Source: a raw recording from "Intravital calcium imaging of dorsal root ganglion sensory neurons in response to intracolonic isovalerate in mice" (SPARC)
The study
The authors image the intact L6 dorsal root ganglion of live, isoflurane-anaesthetised NaV1.8-GCaMP6s mice, exposed by laminectomy with the spine clamped under a confocal microscope. They ask whether isovalerate (200 µM), given into the colon by a rectal catheter, changes the activity of sensory neurons, and whether serotonin signalling is involved, using the 5-HT3 receptor antagonist alosetron, given 10 minutes before isovalerate in a separate group.

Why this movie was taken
It is one of many recordings from 16 female and 22 male mice, collected to compare isovalerate with and without alosetron; this mouse is in the alosetron plus isovalerate group. Grey is GCaMP6s in NaV1.8 neurons, brighter when calcium rises. There is one panel: 186 frames, about 1 s apart, from 0 to about 188 s, 1.66 µm per pixel (field about 850 µm wide). Frames are lightly smoothed, gamma 0.7, with one contrast for the whole movie, so brightness cannot be compared between movies. Movement is not corrected. The protocol step and any enema time are not recorded, so this may be baseline or treatment. The recording was not chosen for what it shows and may be uneventful.

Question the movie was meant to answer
Does calcium in individual neurons of the ganglion change during this recording, and if so in which cells and when?

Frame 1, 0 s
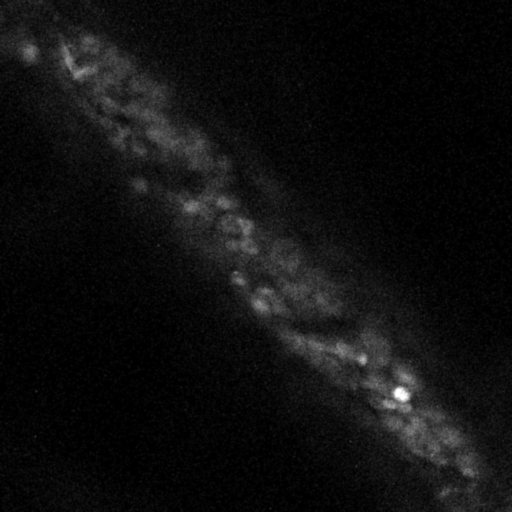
The L6 dorsal root ganglion houses the cell bodies of sensory neurons, including some that innervate the colon. Each soma sits on a side branch of an axon running from peripheral tissue to the spinal cord, so impulses from the gut can invade it and open voltage-gated calcium channels. GCaMP6s, carried here by NaV1.8 neurons (mostly nociceptors), brightens as that calcium binds and fades over a second or more, so single spikes blur together while bursts or sustained loads show well. In other work, isovalerate, a bacterial metabolite, excites gut enterochromaffin cells, whose serotonin can drive 5-HT3 receptors on afferent endings; alosetron would block that step. Which stage this recording covers is unknown.

At the start, most of the ganglion is quiet or only weakly fluorescent: the packed rounded somata form a dim oblique band, several with darker centres, as expected if the sensor is largely kept out of the nucleus. One neuron, roughly 25 µm across, far outshines its neighbours and is filled right through. It probably holds high calcium, from ongoing firing or from damage or poor calcium handling, but strong sensor expression is possible too. Only its change over time can separate these.

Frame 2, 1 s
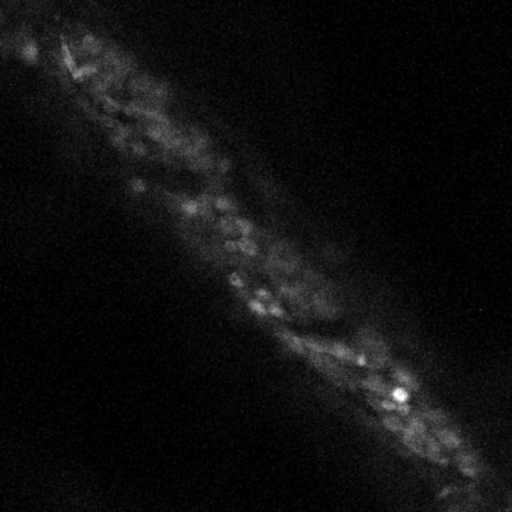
One neuron in the small midway cluster has probably just let calcium in. Its soma, the one nearest the brightest neuron, was barely visible at 0 s and now stands out at roughly twice its earlier signal, while the cell beside it gains only about a fifth. A spike burst invading the soma and opening voltage-gated calcium channels would give such a rise within one cell's outline in a second. The tissue also slides by about 2 µm in this second, and part of the gain shared by the cluster may come from that, so a decay over the next few seconds is needed to be sure.

The brightest neuron stays filled and about as bright as before, which fits a sustained calcium load or strong sensor expression; one second is too short to tell, because GCaMP6s would still be decaying after a burst. No response is shared across the ganglion.

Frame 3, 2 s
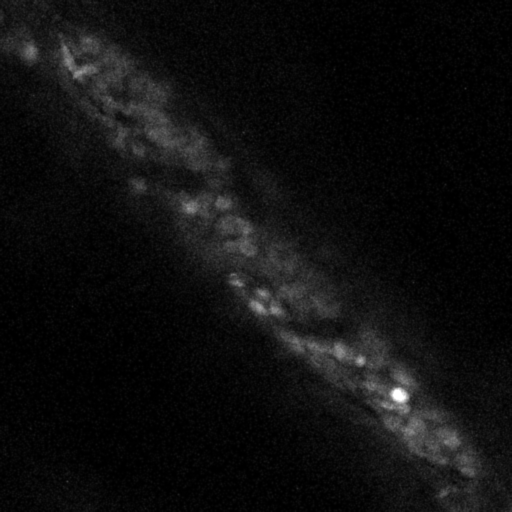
Single neurons are changing independently, which fits calcium moving in each cell better than tissue carried through the focal plane. The brightest soma gains slightly and looks wider, and a small neuron between it and the midway cluster also brightens, going from angular to round. Over the same second, one of the two oval somata touching the brightest cell dims by about a tenth and its partner hardly changes. A shift in focus would be expected to alter touching cells together, and the tissue slides by only about half a micrometre here. The changes are still small, and the brightest cell's centre is at the top of the display range, where further gain would be hidden, so no single burst can be named from this second.

The midway neuron that lit up a second ago has barely dimmed, as expected if GCaMP6s is still holding calcium from that rise. Nothing is shared across the NaV1.8 population.

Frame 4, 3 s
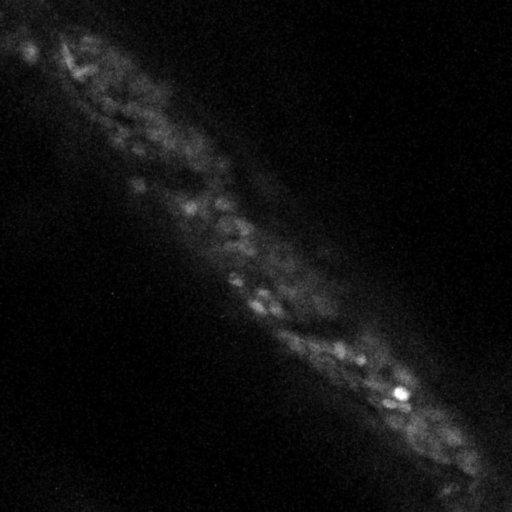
Calcium is probably rising in one of the two somata touching the brightest neuron. This oval cell, the one nearer the midway cluster, gains about a fifth in a second while its partner stays level and the brightest neuron falls slightly. Neighbours moving in different directions argue against a simple swing through the focal plane, although the tissue does slide by about 1 µm. The rise is small and still needs to be followed.

The small neuron between the brightest cell and the midway cluster gains for a second time, and is now clearly above its level at 1 s. The midway neuron that lit up at 1 s is fading, down by about a seventh, while its neighbour holds steady. A rise and then a fade confined to one soma is what a short spike burst leaves behind as pumps and exchangers clear calcium and GCaMP6s releases it. The brightest neuron still saturates at its core, so a single brief spike is unlikely to be the cause.

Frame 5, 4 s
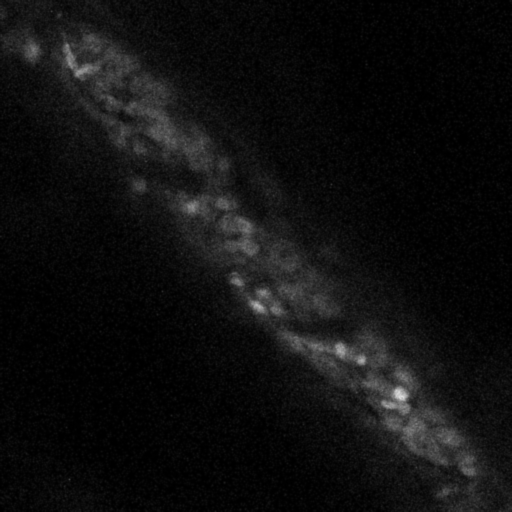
Calcium probably falls in the brightest neuron over this second. Its core was saturated at 3 s and is now mottled and below the top of the range, a loss of over a quarter with only a slight narrowing of the outline. The two somata touching it keep their brightness, so neither a general loss of light nor a local shift in focus explains it well. Pumps clearing calcium after a burst, with GCaMP6s releasing it, could give this rate, though a small movement cannot be fully excluded from one step.

The small neuron between it and the midway cluster moves the other way, and has now gained about 40% since 1 s over three successive rises, which fits calcium building up during firing. In the midway cluster the neuron that lit up at 1 s goes on fading. Several NaV1.8 neurons are therefore active within these four seconds, each on its own schedule.

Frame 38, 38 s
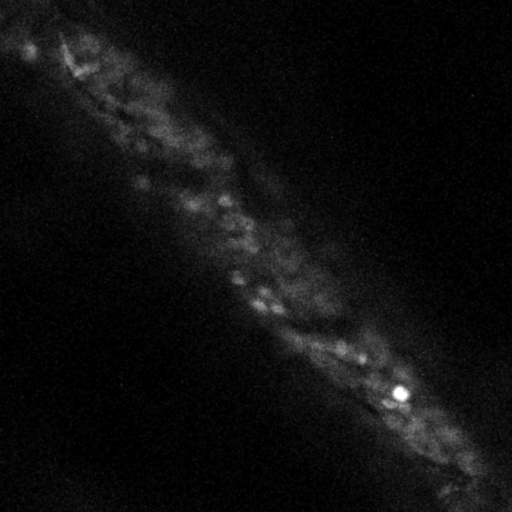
Several neurons have fired in this half minute, each alone. The clearest sits about 40 µm from the brightest cell, beside the two ovals: its soma lights as a ring around a dark, probably nuclear, centre at 8 s and again, more strongly, at 16 s, each time fading over a few seconds. Cells toward the far end at 9 s and beyond the brightest neuron at 22 s do the same, and one above the midway cluster builds to about three times its resting signal by 32 s and fades by 37 s. Rises within a second or a few, then slower decays inside a fixed outline, are what spike bursts leave as calcium enters through voltage-gated channels and is then pumped out.

The brightest neuron fluctuated until about 15 s and has since held a higher level, saturating across its soma from about 28 s. Repeated firing that outpaces clearance is likely; release from internal stores or failing calcium handling is also possible, and saturation hides the peak. One touching oval gains about a third between 34 and 38 s while its partner does not.

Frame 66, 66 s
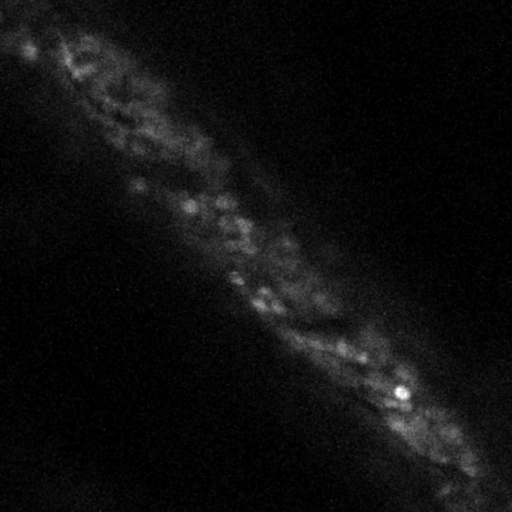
The brightest neuron has left a long high-calcium state. It stayed near saturation from 38 to 63 s, apart from a shallower spell at 51 to 57 s, then lost almost half its signal by 65 s and regained part at 66 s. The touching ovals and the midway cells do not dip with it, so calcium clearance, with a renewed burst at 66 s, explains this better than tissue passing through focus. The loss is about as fast as single GCaMP6s signals fade elsewhere in this ganglion, so firing may simply have paused.

As it falls, another neuron about 55 µm away starts to rise at 63 s and has roughly doubled by 66 s, probably entering its own bout of firing. In the midway cluster, the soma nearest the brightest cell begins brightening at 57 s, climbs to about three times its resting signal at 62 s and fades over four seconds while its partner holds steady, a clear calcium transient. Other single cells fired near 47, 50, 55 and 57 s. The population shows no shared response.

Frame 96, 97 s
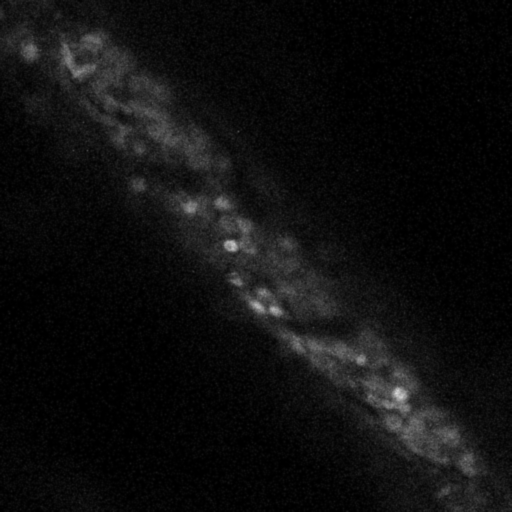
A neuron above the midway cluster has just fired strongly. Its soma, roughly 20 µm across, brightens at 95 s, reaches about three times its resting signal at 96 s and is dimming at 97 s. The signal forms a ring around a dark centre, as expected when calcium fills cytoplasm and the sensor stays out of the nucleus. The same cell gave a smaller transient at 78 s, so it fires intermittently. Single transients also occur in other cells at 87 and 92 s, and at 90 s in the neuron about 40 µm from the brightest cell.

Three other neurons show long plateaus. The cell about 55 µm from the brightest neuron has been raised since 63 s and only falls after about 95 s; one on the opposite flank, some 360 µm from it, is raised from about 66 s, and one at the far end from about 70 s. Quiet tissue keeps the same structure, so focal drift is a poor explanation, and prolonged firing is likely. The brightest neuron does the reverse, sinking into its surroundings at 95 to 96 s before partly recovering, which fits a lull in its firing. Whether any of this comes from the colon, elsewhere or spontaneously is unknown.

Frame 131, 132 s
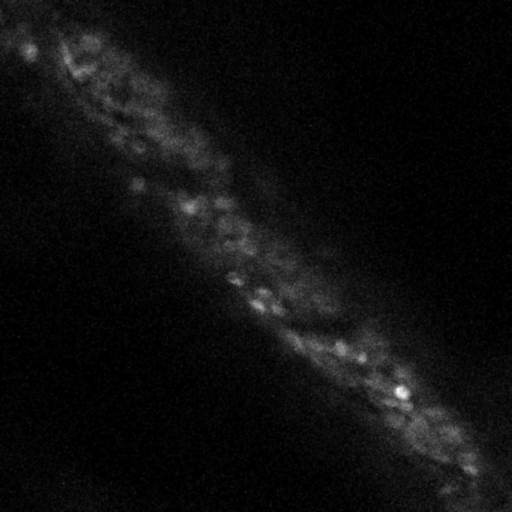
The strongest firing of this interval comes from the neuron about 40 µm from the brightest cell. Its soma lights as a ring around a dark nucleus from 105 s, reaches about four times its resting signal at 107 s and fades over the next few seconds, within a fixed outline. The neuron above the midway cluster has meanwhile returned to rest: its signal decayed with a time constant of nearly 3 s and was almost gone by 102 s, as pumps and exchangers cleared the load. The plateau cells near the brightest neuron and on the opposite flank had also fallen by about 99 s.

The brightest neuron reached its lowest level near 104 s, then climbed to a saturated plateau from about 112 to 122 s before becoming variable again. It has probably paused and resumed firing.

At 132 s a neuron between the midway cluster and the brightest cell brightens by about a quarter in one second, whereas the small bright soma beside it hardly changes. Calcium entry during a burst is likely; its decay is still to come. Activity remains scattered among single cells, and the trigger, colonic or otherwise, is unknown.

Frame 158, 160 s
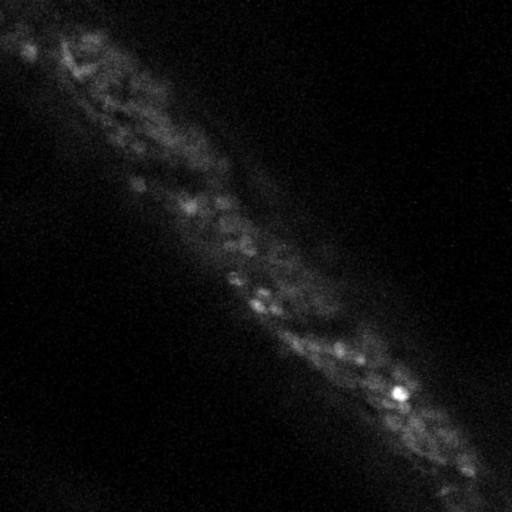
Single neurons go on firing, each at its own time. The cell above the midway cluster gives two more small transients, at 140 and 150 s, and one beyond the brightest neuron jumps to more than twice its resting signal at 142 s and fades over about four seconds. A soma toward the far end fires at 150 s, and another at that end is raised from about 153 s, peaking near 155 s. In each, a quick rise and slower fade inside one outline points to a spike burst rather than movement.

The neuron between the midway cluster and the brightest cell faded over about three seconds after 132 s, which supports calcium clearance after that rise. It is weaker at 156 s and brighter again by 160 s, while the small bright soma beside it stays level, so another rise in calcium is probable.

The brightest neuron dims at 156 s, recovers by 158 s and saturates again at 160 s. Its touching neighbours do not follow, so renewed bursts on a raised calcium load are likelier than a change of focus. No response is shared across the NaV1.8 population.

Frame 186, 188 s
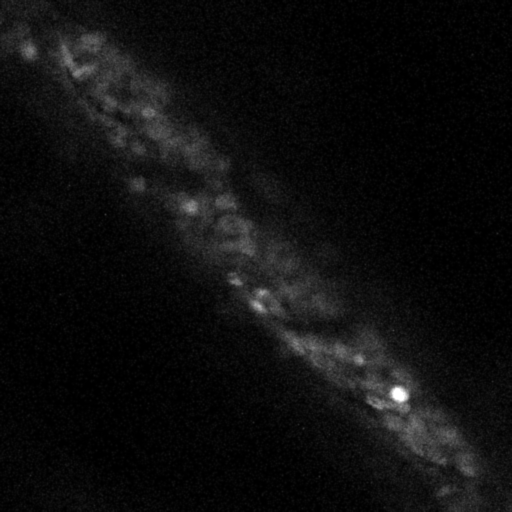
The neuron about 40 µm from the brightest cell fires again, giving the strongest transient of the recording. It is at rest at 183 s, bright by 184 s, peaks near 185 s at about five times its resting signal and fades to a dim ring by 188 s. Its outline persists while its signal falls, and the brightest neuron gains over the same seconds, so movement through focus is a poor explanation. The cytoplasm lights around a dark, probably nuclear, centre, as expected for calcium entry during a spike burst; the fade over about three seconds fits clearance by pumps and exchangers plus GCaMP6s unbinding. The same cell fired at 8, 16, 90 and 107 s.

A soma toward the far end that has fired several times before, most recently at 150 s, brightens sharply at 188 s, probably in another burst, though the recording ends before any decay. The brightest neuron returns to saturation after a lower spell, so its load still comes and goes.

Activity is thus spread over many neurons and mostly unsynchronised. It cannot be tied to isovalerate, the colon or alosetron.

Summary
NaV1.8 sensory neurons report invading spikes as calcium entry into the soma, which GCaMP6s turns into brightness. Throughout this recording more than 20 neurons, scattered along the ganglion, showed transient rises, most of them at unrelated times. The typical event rises within a second or two and fades with a time constant of about 2 to 3.5 s inside a fixed outline, as expected for a spike burst followed by clearance. A neuron about 40 µm from the brightest cell fired at 8, 16, 90, 107 and 184 s. One above the midway cluster fired at 17, 55, 78, 95, 140 and 150 s, and one beyond the brightest neuron at 22, 92 and 142 s.

A few cells held calcium for longer. The brightest neuron was near saturation from about 18 to 63 s, sank to its lowest level near 104 s, saturated again from 112 to 122 s, and then fluctuated. Another soma about 55 µm away was raised from about 63 to 95 s. Tissue movement was small and does not account for these signals: neighbours do not follow them, and the same cells show abrupt rises but no matching abrupt dips below rest.

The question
Yes. Calcium changes in many individual neurons, repeatedly and mostly out of step. The repeated transients of the three cells named above are the firmest cases. The midway-cluster soma nearest the brightest neuron also fires often, most strongly at 62 and 99 s. The rise at 132 s between that cluster and the brightest neuron decayed over about 3 s and is probably calcium too. The brightest neuron's slow phases are likely calcium; its second-to-second flicker probably is as well, though saturation hides its peaks and small axial movements cannot be excluded. No response is shared across the whole ganglion. In other work on GCaMP6s mice with an inflamed paw, spontaneous transients in lumbar ganglion neurons stopped when the nerve was blocked with lidocaine, so they reported incoming impulses (PMC11017743). With no recorded enema time, and only an estimated 1 to 2% of ganglion neurons projecting to the distal colon (PMC4602093), nothing here tests isovalerate, alosetron or a colonic origin.

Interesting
Three neurons show overlapping plateaus: the soma near the brightest cell (63 to 95 s), one on the opposite flank some 360 µm from it (66 to 97 s), and one at the far end (70 to 102 s). Quiet tissue keeps its structure, so focal drift is unlikely. They may share a slow peripheral input, or coincide by chance. Confidence is moderate that the plateaus are real and low that they are linked. Repeating the recording with a timed stimulus and a nerve block would test it.

The brightest neuron is filled almost throughout, even when dim, whereas others show dark centres. Sensor in the nucleus would suggest overexpression or damage from exposure, though blur from a thick optical section could also fill it. Confidence is low. A nuclear stain and a cell-death dye afterwards would test this.

Neighbours do not appear coupled here. The neuron about 40 µm from the brightest cell fires five clear bursts, and the brightest cell rises after some and falls after others. In other work, colonic inflammation increases gap-junction coupling among satellite glia and the excitability of colon-innervating neurons (PMC4602093). This recording gives no sign of such spread between these two cells, although saturation limits the comparison.

